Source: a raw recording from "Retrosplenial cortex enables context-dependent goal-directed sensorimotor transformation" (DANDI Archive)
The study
How background-sound context changes cortical activity between whisker sensation and licking in head-fixed mice. In some sessions a blue laser is aimed at one cortical site per trial, to excite inhibitory neurons in VGAT-ChR2 mice or as a light-only control.

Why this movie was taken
One of many session excerpts, not chosen for its content. Awake mouse PB206, probably without ChR2 (inferred); left dorsal cortex through cleared skull, widefield jRGECO1a (brighter: more population calcium; cells unresolved). One dF/F panel, -2.5% (black) to +6.5% (white), each pixel's 25th percentile subtracted; no haemodynamic, motion or bleaching correction, so blood volume also alters brightness. Anterior right, lateral up, midline at bottom; top right corner is outside the brain. Raw pixels 27.8 µm, enlarged 2x; 0.1 s per frame (5 averaged). Four 5 s trials in pink noise are joined, so the picture jumps at 5, 10 and 15 s. Laser (x from left, y from top): 1-2 s (16%, 17%); 6-7 s (83%, 60%), with whisker deflection at 6 s; 11-12 s (94%, 89%); 16-17 s, control site off the left edge. The other trials have no stimulus; no lick responses recorded, other movements unlisted. A bright spot under the laser would be an artefact. Approximate atlas positions: whisker S1 (36,42), whisker S2 (34,26), whisker M1/M2 (70,81), retrosplenial (43,90).

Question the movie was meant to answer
Does cortical fluorescence change around whisker deflection or laser light, where and when, and how does it vary without a stimulus?

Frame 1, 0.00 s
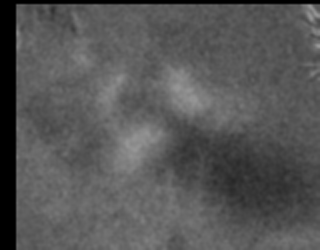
The dorsal cortex of this awake mouse is a sheet of connected sensory and motor areas. When its neurons fire, calcium enters and jRGECO1a brightens, so each pixel pools many cell bodies and much neuropil, probably weighted toward the upper layers. Whisker deflection normally drives the brainstem, thalamus and then whisker S1, followed within tens of milliseconds by whisker S2 and whisker motor cortex; 0.1 s frames will blur that order. The experiment tests one deflection, and laser light at several sites. If this mouse lacks ChR2, the light should not recruit inhibitory neurons, though it could still be seen or cause artefact.

No stimulus has been given yet, but the cortex is already unevenly active. Calcium signal is raised in patches flanking whisker S1: toward S2, on its medial side, and anterolaterally, probably in face or forelimb somatosensory cortex. Whisker S1 itself is dimmer than these patches. Frontal motor cortex, reaching whisker M1/M2, sits at or below its usual low level, while retrosplenial cortex is intermediate. This pattern fits ongoing activity tied to posture, small movements or internal state, but none of these is recorded. Slow blood-volume changes could also contribute, particularly to the broad frontal dimness.

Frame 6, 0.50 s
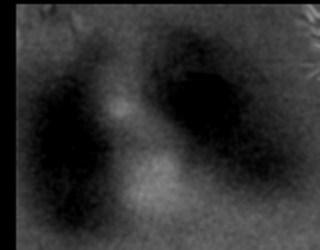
Without any stimulus, the cortex reorganises its activity within half a second: a focus of activity moves across somatosensory cortex while the regions around it go quiet. Population calcium first peaks anterior to whisker S1, close to the tongue-jaw representation, then fades there as the focus shifts posteromedially and strengthens beside whisker S1. It now divides between a small patch over whisker S1 and a broader one medial to it, probably hindlimb or trunk cortex. This could be a travelling wave carried by horizontal connections, or successive recruitment of body-map areas by movement or thalamic input.

Meanwhile, anterolateral sensory cortex and posterior, probably visual, cortex fall to the bottom of the display range, the posterior drop mostly in the last 0.1 s. Such fast, regional loss suggests that neurons stop firing together and calcium clears, as in the synchronised lulls of quiet wakefulness. Blood volume usually changes more slowly, so it is unlikely to explain this alone.

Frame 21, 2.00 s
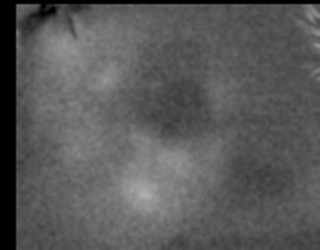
Orofacial sensorimotor cortex falls deeply silent just before limb and trunk somatosensory cortex goes through a full burst. From 0.5 to 0.7 s calcium sits at the display floor from tongue-jaw S1 to anterolateral motor cortex, then partly recovers at 0.8 s. Limb-trunk cortex and a medial strip fire together at 0.8-0.9 s, resolve into two limb-trunk foci by 1.0 s, fade by about 1.4 s, and the more posteromedial focus reactivates at 1.9-2.0 s. Marks at the brain's edge flicker beside both events, so limb or trunk movement could drive this repeatedly recruited circuit. Posterior cortex recovers from its first lull within 0.1 s, with a weaker return at 0.7-0.8 s.

The laser is on posterolateral cortex from 1 to 2 s, and a patch there brightens from 1.1 s, in the place and at the time expected of light artefact. At 1.7-1.9 s a brighter focus peaks about 1 mm away, over auditory cortex and adjoining S2, so real activity probably joins the artefact. No local dimming surrounds the light, so there is no clear sign of recruited inhibition, consistent with absent ChR2. The limb-trunk burst began before the light, and the rebound near its end could be coincidence.

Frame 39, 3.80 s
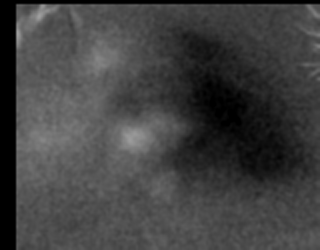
After the laser ends, cortex passes from a spreading active phase into coordinated silence, with one strong, brief burst on the way and no further stimulus. The limb-trunk focus peaks at 2.1-2.2 s and joins an arc reaching anterolaterally. By 2.6 s activity is centred near tongue-jaw sensorimotor cortex, while the original focus fades. This could be a travelling wave or sequential recruitment during movement.

By 2.9 s activity is weak and diffuse. The anterolateral territory then flickers: it rises at 3.1 s, drops at 3.2 s, and fires a strong burst with weaker frontal motor activity at 3.3-3.4 s. That burst is lost within 0.1 s, and by 3.7-3.8 s the same cortex sinks into a deep band reaching frontal motor areas. A smaller lull posteromedial to whisker S1 comes at 2.8 s, lifts, and returns from 3.1 to 3.4 s regardless of these anterior swings. Activity beside whisker S1 at 3.2 s ends on its anteromedial side by 3.8 s. Such fast, patterned swings suggest synaptic drive arriving and being withdrawn; slow blood-volume changes alone fit poorly.

The posterolateral patch loses about half its signal within 0.1 s of light-off, strengthening the artefact reading. The late silence follows over a second after light-off and resembles the pre-laser lulls, so direct light-driven inhibition is unlikely.

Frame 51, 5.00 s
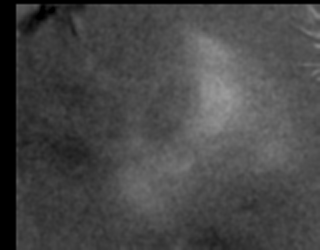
Without any stimulus, the cortex keeps alternating between regional silence and activity. The anterior lull mostly refills within 0.1 s at 3.9 s, with a small focus near tongue-jaw motor cortex, and a new lull opens on the anterior side of whisker S1 at 4.0 s. This weakens as it shifts posteriorly onto whisker S1 by 4.4 s, while activity returns in medial limb-trunk cortex at 4.2 s, then near tongue-jaw cortex at 4.4 s. That activity fades, and by 4.8 s the balance has reversed, with calcium raised around whisker S1 and anterior cortex dim again. Separate thalamic or movement-related inputs could explain this swing of roughly a second better than one travelling down-state, because the first lull lifts before the next appears.

The 5.0 s frame opens a separate trial, so its pattern did not evolve from 4.8 s. Before stimulation, an anterolateral band and medial limb-trunk cortex are already active, with whisker S1 and the cortex just in front of it relatively quiet. This sets the baseline for the coming deflection. The sharp posterolateral dark mark recurs without laser, supporting vessel change or motion.

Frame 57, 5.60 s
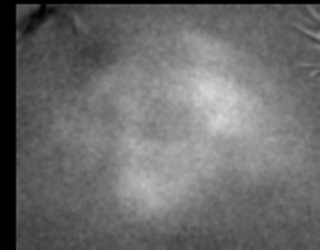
Before any whisker deflection or laser, somatosensory cortex builds strong spontaneous activity in two linked territories that trade dominance. Limb-trunk cortex more than doubles within 0.1 s and plateaus by 5.2-5.3 s, spreading anteriorly, while the anterolateral focus, probably tongue-jaw or neighbouring face cortex, dips only slightly. The anterolateral focus then strengthens from 5.4 s and is the strongest by 5.6 s, with limb-trunk cortex still active. This fits recurrent exchange between body-map areas, or successive limb and face movements, rather than a single one-way wave.

A quiet pocket between them sharpens at 5.1 s, then fills from 5.2 s as calcium rises around it, perhaps through horizontal input. It lies anterior to the whisker S1 atlas point. Whisker S1 itself joins moderately by 5.6 s, so the deflection at 6 s will meet an already active cortex. Part of the latest rise is nearly field-wide, so motion or blood volume may contribute.

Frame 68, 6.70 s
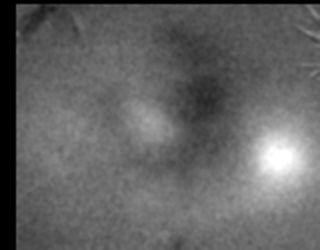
The strong spontaneous burst collapses just as the whisker is deflected. Limb-trunk cortex has been fading since 5.6 s, and the orofacial territory around tongue-jaw S1, still above 4% at 5.9 s, falls to 2.5% at 6.0 s, before laser light is visible. Whisker S1 gives no detectable sensory response: its calcium stays near 2% from 5.6 to 6.3 s, and the faint patch there at 6.2 s stands out mainly because cortex around it dims. Whisker S2 shows no distinct rise either. Already high calcium and a network just leaving an active phase may have masked or blunted a response.

Activity then jumps to tongue-jaw S1 at 6.3 s while posterior cortex dips. By 6.7 s a compact focus lies on whisker S1's anteromedial side, too late for first-pass sensory input; ongoing activity, feedback or whisking could explain it. The formerly strongest anterolateral territory falls silent from 6.6 s.

The intense frontal spot stays in place as cortex changes, so it is largely laser artefact, and its halo obscures any whisker motor response. The lull is delayed, off-centre and like earlier ones, so light-driven inhibition is not needed.

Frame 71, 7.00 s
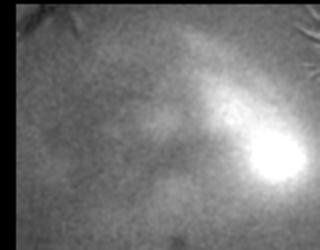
Anterolateral cortex swings from silence to a strong burst in about 0.3 s. The focus beside whisker S1 peaks at 6.8 s, then fades. The lull in front of it narrows and retreats posteriorly as activity enters from its frontal and lateral side at 6.9 s. By 7.0 s an oblique band is active, strongest in probable orofacial or forelimb sensorimotor cortex, while posterior cortex dims slightly. The near-simultaneous rise along this band suggests shared thalamic or corticocortical drive, with the returning activity filling in the lull.

The burst comes about 0.9 s after whisker deflection, so it is not a first-pass sensory response. It could reflect spontaneous network recovery or an unlisted face or forelimb movement; licking was not recorded.

The laser spot keeps its place but enlarges and merges with the band, so neural signal probably adds to the artefact. Strong activity directly beside it during illumination argues against broad light-driven silencing, though saturation hides the site itself.

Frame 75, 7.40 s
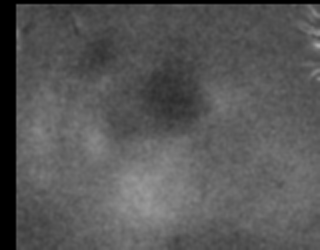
The burst spreads posteriorly through somatosensory cortex, then collapses across almost the whole territory. From 7.0 to 7.1 s tongue-jaw S1 doubles to about 6%, and activity extends back to whisker S1, which is near its peak by 7.1-7.2 s. The anterolateral starting point is still bright at 7.2 s, so this is an expanding burst rather than a packet that moves on. By 7.3 s most of the territory has lost about half its signal, and by 7.4 s a lull just below baseline sits where activity peaked at 7.1 s, with a smaller one near whisker S2, while limb-trunk cortex is now the most active. Horizontal excitation could carry the spread, and feedback inhibition, or lost recurrent drive, could end it.

The fall is fast but possible for this indicator if firing nearly stops: jRGECO1a half-decay in vivo is 0.11-0.18 s in Thy1 mice and about 0.39 s after viral expression (PMC6181368). A simultaneous shift at the edge outside the brain means motion may exaggerate it. Whisker S1's activation comes over a second after deflection, so it is not the first sensory response.

The frontal laser spot fades by 7.3 s, a tail also seen at laser sites in another recording of this mouse; blue light is known to photoswitch jRGECO1a (PMC4846379), and residual burst calcium may add.

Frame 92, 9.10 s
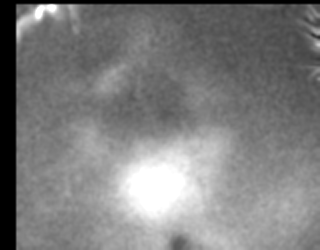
Medial somatosensory cortex fires the strongest limb-trunk burst so far, about three seconds after whisker deflection and two after the laser. The medial activity seen at 7.4 s first fades. Activity refills the lull anterior to whisker S1 by 7.7 s while whisker S1 goes quiet, and at 7.8 s a compact focus fires there with a weaker frontal motor partner. It shifts closer to whisker S1 by 8.0 s and stays active until 8.4 s, when whisker S1 has joined, then weakens at 8.5 s. A brief focus appears anteromedial to whisker S1 at 8.7 s, and at 8.8 s a second one fires anterolaterally, while the first trails posteriorly.

Both then give way: probable hindlimb or trunk cortex rises abruptly at 8.9 s and saturates the display by 9.1 s, with weaker rises in retrosplenial and medial frontal motor cortex. This spot is not a laser target and no light is on, so artefact is unlikely. The posterolateral edge brightens in the same frame as the limb-trunk rise begins, suggesting the brain moved. A body movement could explain both, with limb-trunk cortex receiving sensory feedback and motor copies. Motion or blood volume may add to the wider brightening, but the compact focus is probably neural.

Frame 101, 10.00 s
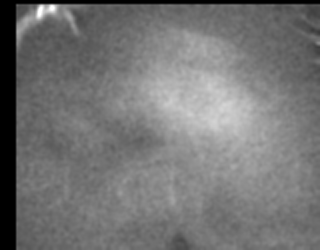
Limb-trunk cortex stays strongly active until the trial ends, losing only about a fifth of its displayed peak. Its saturated core shrinks from 9.2 to 9.4 s, while a smaller focus rises anterolaterally, probably in tongue-jaw or forelimb sensorimotor cortex, and persists more weakly. At 9.5 s calcium rises again along the anterior flank of the limb-trunk burst, stretching it into an oblique band at 9.6-9.7 s, before the whole territory weakens at 9.8 s. This renewed, shifting activity implies continued firing rather than simple indicator decay, perhaps spreading from trunk or hindlimb into forelimb representation through horizontal connections, or following a sequence of limb movements.

The lull beside this burst contracts toward whisker S1 and eases by 9.8 s, which fits local suppression or lost drive lifting as the burst weakens.

The 10.0 s frame opens another trial: broad anterolateral activity with quieter limb-trunk cortex is a new baseline, not a continuation. The edge glare that began with this burst lasts through it and into the new trial, so the brain probably settled in a new position, as after a posture change, while limb-trunk activity did not stay high.

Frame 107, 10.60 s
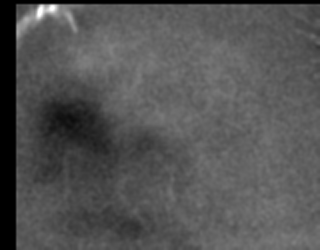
Without stimulus or laser, activity drains from anterolateral cortex and ends in a posterior lull. The broad field fades and by 10.2-10.3 s has split, leaving a more anterior focus, probably in sensorimotor cortex, and a weaker patch nearer whisker S1. By 10.4 s this patch strengthens over whisker S1, and by 10.5 s it outlasts the anterior focus. At 10.6 s only a faint rise remains, posterolateral to whisker S1. A wave toward whisker cortex could explain this, as could staggered recruitment of separate body-map areas.

Posterior, probably visual, cortex dips by 10.2 s, partly recovers, then falls steeply from 10.4 s, more laterally. By 10.6 s the lull extends toward whisker S1, with a weaker drop near retrosplenial cortex. It begins where activity was not high just before, so silence in a burst's wake, as at 7.4 s, is not the general rule; lost thalamic or cortical drive fits better. Motion or blood volume may add to the wider dimming.

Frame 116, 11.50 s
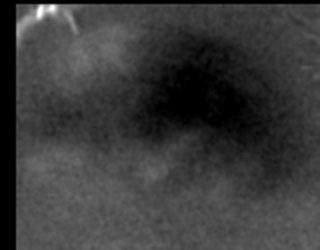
The cortex passes through several deep, brief silences with a burst between them, and the laser is not clearly driving any of it. Posterior, probably visual, cortex drops to the display floor at 10.7 s, partly refills for 0.2 s, then returns to the floor at 11.0 s. A second lull opens at 10.8 s between tongue-jaw and limb-trunk cortex, perhaps in forelimb representation, and is gone 0.1 s later. By 11.2 s the posterior lull has largely refilled, and a strong burst covers whisker S1 and cortex just anterior to it, without any whisker deflection. Recurrent excitation after a shared down-state could explain it, as could whisking.

Anterolateral cortex dips at 11.1 s, eases during the burst, then falls to the display floor by 11.3 s; by 11.5 s this lull covers the burst's anterior part and reaches toward frontal motor cortex. With jRGECO1a half-decays of 0.11-0.39 s in vivo (PMC6181368), such drops need local firing to stop almost completely; steady edge glare argues against motion.

The laser is at the far anteromedial cortex, which shows neither a bright spot nor dimming beyond a slow medial decline. The light may hardly reach labelled tissue here, so this trial says little about its effect. The silences begin well away from it, so spontaneous network dynamics fit best.

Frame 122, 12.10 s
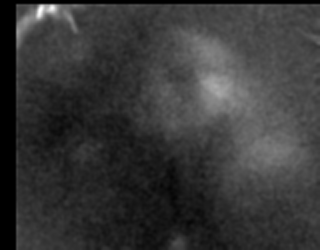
The anterolateral cortex rebounds from deep silence into a burst, and a frontal motor area joins it. The lull is still deep at 11.6 s, then largely refills within 0.1 s. A small focus appears inside it, probably in face or forelimb sensorimotor cortex, and drifts posteromedially until 12.0 s. At 12.1 s a stronger focus ignites farther anterolaterally, a second recruitment rather than the same wave moving on. Refilling from within suggests renewed thalamic or recurrent drive.

Frontal motor cortex brightens from 11.8 s near the laser site of the 6-7 s trial. The light is elsewhere now, so real activity can arise there, supporting my view that neural signal added to that artefact. Its co-activation with sensorimotor cortex suggests corticocortical coupling or an unrecorded movement.

Medial and posterior cortex dim more gradually, perhaps through reduced activity or blood volume after the 11.2 s burst. The rebound begins before light-off at 12 s, so release from laser inhibition does not explain its start, though the 12.1 s surge follows light-off closely.

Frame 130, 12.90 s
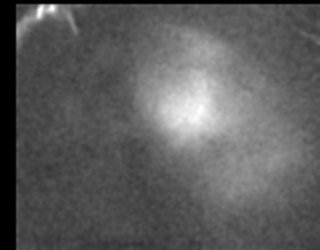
Somatosensory and frontal motor cortex now fire as matched pairs, alternating between two positions until one builds into a saturating burst. The anterolateral focus and its frontal partner strengthen together at 12.2 s, then largely collapse by 12.4 s. At 12.5 s activity reappears more posteromedially, between that focus and whisker S1, with a faint frontal patch nearer whisker M1/M2. The first pair returns at 12.6 s, and by 12.8 s the second fires strongly, spreading further at 12.9 s.

Because the frontal patch shifts medially whenever the sensory focus shifts posteromedially, reciprocal projections linking matching sensory and motor body maps are a likely basis. The switching could follow a sequence of face and limb movements, or internal dynamics; this argues against one smooth wave.

Posterior cortex brightens more gradually and broadly, so arousal-related activity, blood volume or motion may contribute. The laser is off and its site stays unremarkable; repeated switching makes simple release from laser inhibition a poor explanation for the 12.1 s surge.

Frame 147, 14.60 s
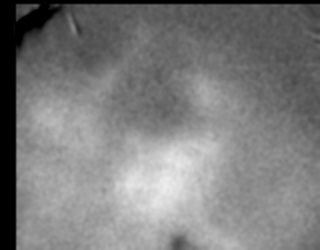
Orofacial sensory and frontal motor cortex keep flipping between paired positions, then activity switches abruptly to limb-trunk cortex. The burst moves anterolaterally at 13.0 s, posteromedially by 13.2-13.3 s, anterolaterally again at 13.4-13.5 s, then posteromedially at 13.6 s before almost fading at 13.7 s. The next burst saturates at 13.9 s between tongue-jaw S1 and whisker S1, and moves anterolaterally at 14.2-14.3 s. The frontal patch follows, lying more medially whenever the sensory focus is posteromedial. This matches the mirror-like projection from sensory to motor cortex found by stimulating sensory cortex in other awake mice (PMC11469677), though a sequence of face and limb movements could drive both. Intermediate positions, as at 13.2 s, leave room for a paired wave.

At 14.4 s that burst weakens as limb-trunk cortex rises, and by 14.6 s limb-trunk cortex fires strongly, with broad posterior brightening and a relative lull anterior to whisker S1. The posterolateral edge turns dark at 14.4 s, in the same frame as the steepest limb-trunk rise, much as an edge change accompanied the 8.9 s onset, so a body movement that shifted the brain is likely. Limb feedback and motor copies could drive the compact burst; motion or blood volume may inflate the wider rise. No stimulus accompanies the switch.

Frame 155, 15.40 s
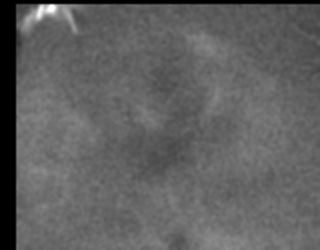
Limb-trunk cortex keeps firing until the trial ends: its burst loses about a third by 14.8 s, partly recovers by 14.9 s and stays in place, while a rim of activity persists around the lull near whisker S1, including a small patch toward whisker S2. This uneven weakening implies sustained input, perhaps from prolonged movement. The dark posterolateral edge also persists, so displacement may still inflate the wider brightness.

The 15.0 s frame starts a separate trial, so limb-trunk quiet there is not the burst's collapse. Anterior sensorimotor cortex is active at first, then fades by 15.1 s as a weak focus forms anterior to whisker S1. By 15.3 s a shallow lull covers that focus and extends medially toward limb-trunk cortex; by 15.4 s it is splitting around faint activity anteromedial to whisker S1, and a small anterolateral patch remains. Calcium there only returns to its usual low level, well short of the floor-level silences seen earlier, so raised activity is subsiding rather than switching off. Withdrawal of shared drive followed by local re-entry could explain it, and broader dimming could include blood volume. No laser is on, so this decline is spontaneous and a caution for reading the 16 s trial.

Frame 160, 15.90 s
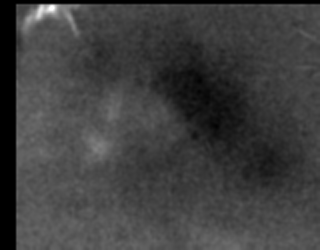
Just before the laser is due, sensorimotor cortex goes from a brief burst to a deep silence, so this drop cannot be a laser effect. Activity returns at 15.5 s along an oblique band from anterolateral sensory toward frontal motor cortex, and by 15.6 s concentrates in a focus well anterior to whisker S1, probably in tongue-jaw motor cortex. It fades at 15.7 s while a lull holds along its posterior flank. By 15.8 s a lull lies close to where the focus had peaked, then within 0.1 s the whole band drops nearly to the display floor.

The lull's forward shift suggests an advancing down-state, but the final drop is nearly simultaneous along the band, fitting a shared loss of thalamic or recurrent drive. A small patch posteromedial to whisker S1, probably trunk or parietal cortex, strengthens meanwhile, so silencing is not global. A fall of about 2.5% in 0.1 s requires firing to stop almost completely, given jRGECO1a half-decays of 0.11-0.39 s in vivo (PMC6181368); slight motion or blood volume may deepen the broader dimming. The 16 s laser will therefore meet an already silent anterior cortex, where any later rise could be spontaneous recovery.

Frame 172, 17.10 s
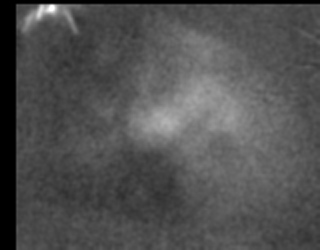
The anterior silence eases slightly at 16.0 s, returns to the display floor, then breaks up as activity re-enters through it. At 16.1-16.2 s a deep lull stretches from tongue-jaw S1 to anterolateral motor cortex. Its sensory part then shifts about 1.5 mm posteriorly by 16.5 s, ending close to whisker S1, while a second lull lies medially, between frontal and limb-trunk cortex, and is the deeper one at 16.4 s. A pace of about 5 mm/s suits a slow wave of lost recurrent firing better than direct axonal spread, but the split means separate local losses and recoveries could mimic movement.

A small focus appears between the two lulls beside whisker S1 at 16.4 s and others in front by 16.5 s; they join into a band by 16.7 s and a single focus toward tongue-jaw S1 at 16.8 s. Two weak patches remain at 16.9 s, one over whisker S1, before an anterior burst by 17.1 s, peaking anteromedial to whisker S1. Medial cortex stays quiet. Renewed thalamic or recurrent drive, or unrecorded movement, could cause this.

The off-brain control light adds no bright spot, and recovery starts before it ends. Activity also rose near light-off in earlier trials, so a visual or arousal effect remains possible, but spontaneous bursts are too frequent to tell.

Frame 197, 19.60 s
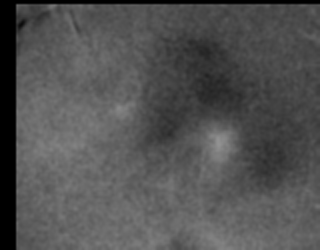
Orofacial sensory and frontal motor cortex fire a run of strong bursts, broken by a brief limb-trunk takeover, and end below baseline together. At 17.5 s tongue-jaw S1 saturates, with a second patch anteromedial to whisker S1 and a frontal motor patch. The focus moves posteromedially at 17.7-17.8 s and anterolaterally at 17.9 s. At 18.0-18.1 s moderate limb-trunk activity replaces it, in the same frame that the bright edge mark disappears, so a body movement may have triggered the switch.

Anterolateral cortex recovers from 18.3 s, bursts with a frontal partner at 18.5 s, and narrows to one focus nearer whisker S1 at 18.7-18.8 s. A stronger burst at 19.0 s saturates toward tongue-jaw motor cortex, again with a frontal patch. Activity nearly collapses at 19.2 s, saturates near tongue-jaw S1 at 19.3 s, and collapses again by 19.5 s. These rapid re-ignitions suggest repeated recurrent or thalamic drive, or rhythmic face or forelimb movement.

At 19.6 s lulls about 1% below baseline cover both the anterior sensory territory and a frontal site, fitting loss of reciprocal or shared drive. A focus survives between them, probably in forelimb or tongue-jaw motor cortex, and a small patch remains over whisker S1. The laser is off throughout, so no light effect is needed.

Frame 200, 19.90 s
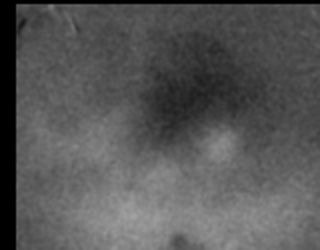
Cortical activity moves toward the midline as anterior sensory cortex falls further below baseline. Whisker S1 and the forelimb or tongue-jaw motor focus first strengthen together by 19.7 s, without whisker deflection, perhaps through corticocortical coupling or self-generated movement. Whisker S1 weakens within the next 0.1 s, while the anterior focus holds and then fades by 19.9 s. The lull anterior to whisker S1 broadens and deepens modestly, but the frontal lull has mostly refilled by 19.8 s, so frontal cortex can recover without its sensory partner.

By 19.9 s calcium signal is raised in limb-trunk cortex and along a broad medial strip from near retrosplenial to medial frontal cortex, including whisker M1/M2. Body movement or arousal could recruit these areas, but the darkening midline mark leaves room for displacement or blood volume. With the laser off for nearly three seconds, spontaneous switching is sufficient; across the movie, such swings make any single-trial stimulus effect uncertain.

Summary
Dorsal cortex is a sheet of linked sensory and motor maps, and jRGECO1a reports their pooled calcium. In this awake mouse, regions kept swinging between bursts and silence within tenths of a second to about a second, mostly without any stimulus. Probable limb-trunk cortex fired at 0.8, 2.1, 5.6, 9.1 and 14.6 s. Cortex around tongue-jaw S1 burst at 3.4, 5.8, 7.0, 13.0, 13.9, 14.3, 17.5, 19.0 and 19.3 s. The deepest lulls came in posterior cortex at 0.5, 10.7 and 11.0 s and in anterior cortex at 0.6, 11.5 and 16.2 s. Some activity spread like a wave, as at 7.0-7.2 s; elsewhere whole bands rose or fell almost together. Frontal motor cortex usually followed sensory cortex, but recovered alone at 19.8 s. Horizontal and corticocortical excitation, shared thalamic drive and unrecorded movement could all contribute. The steepest drops need firing to stop almost completely, given jRGECO1a half-decays of 0.11-0.39 s in vivo (PMC6181368); blood volume or motion may inflate broader changes.

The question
Partly. Spontaneous variation is clear: strong bursts and lulls occur before any stimulus (5.0-5.6 s, 15.5-15.9 s) and long after it (9.1 s, 14.6 s). The single whisker deflection at 6 s gives no detectable whisker S1 or S2 response: whisker S1 stays near 2% while a spontaneous burst collapses around it, and laser light obscures motor cortex. In other mice too, ongoing activity explains much of the trial-to-trial variance of sensory responses (PMC6510533). Laser light produces bright patches at the posterolateral (1.1-2.0 s) and frontal (6.1-7.2 s) sites, mainly artefact. The 11-12 s site shows neither brightening nor local dimming, so light may hardly have reached labelled cortex there. No silencing can be assigned to light, consistent with absent ChR2 but not proof of it. One trial per condition cannot separate weak effects from ongoing activity.

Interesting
1. Frontal patches shift medially as sensory foci shift posteromedially, most clearly at 12.1-14.3 s (correlation 0.95) and across other active frames (0.86). The relation recurs in a second recording of this mouse (0.88) and more weakly in another mouse (0.65). It fits the mirror-like sensory-to-motor projection found by stimulation (PMC11469677), but shared movement could also cause it. Face and limb video over many trials, then silencing one partner, would test this.

2. Part of a lull shifts about 1.5 mm backwards in 0.3 s (16.2-16.5 s), roughly 5 mm/s, while another part stays medial. It may be a travelling down-state during wakefulness; low to moderate confidence, since separate local drops could mimic movement. Multisite electrophysiology with pupil tracking would show whether firing stops in sequence, and in which arousal state. Haemodynamic-corrected imaging would exclude blood volume.

3. The abrupt limb-trunk onsets at 8.9, 14.4 and 18.0 s each coincide, within 0.1 s, with a sudden change of the marks at the brain's edge. Body movements that shift the brain and drive limb feedback are the likely link; moderate confidence, because displacement itself alters brightness and edge marks also change at other times. Motion-corrected imaging with limb tracking, and a calcium-insensitive reference channel, would separate these.

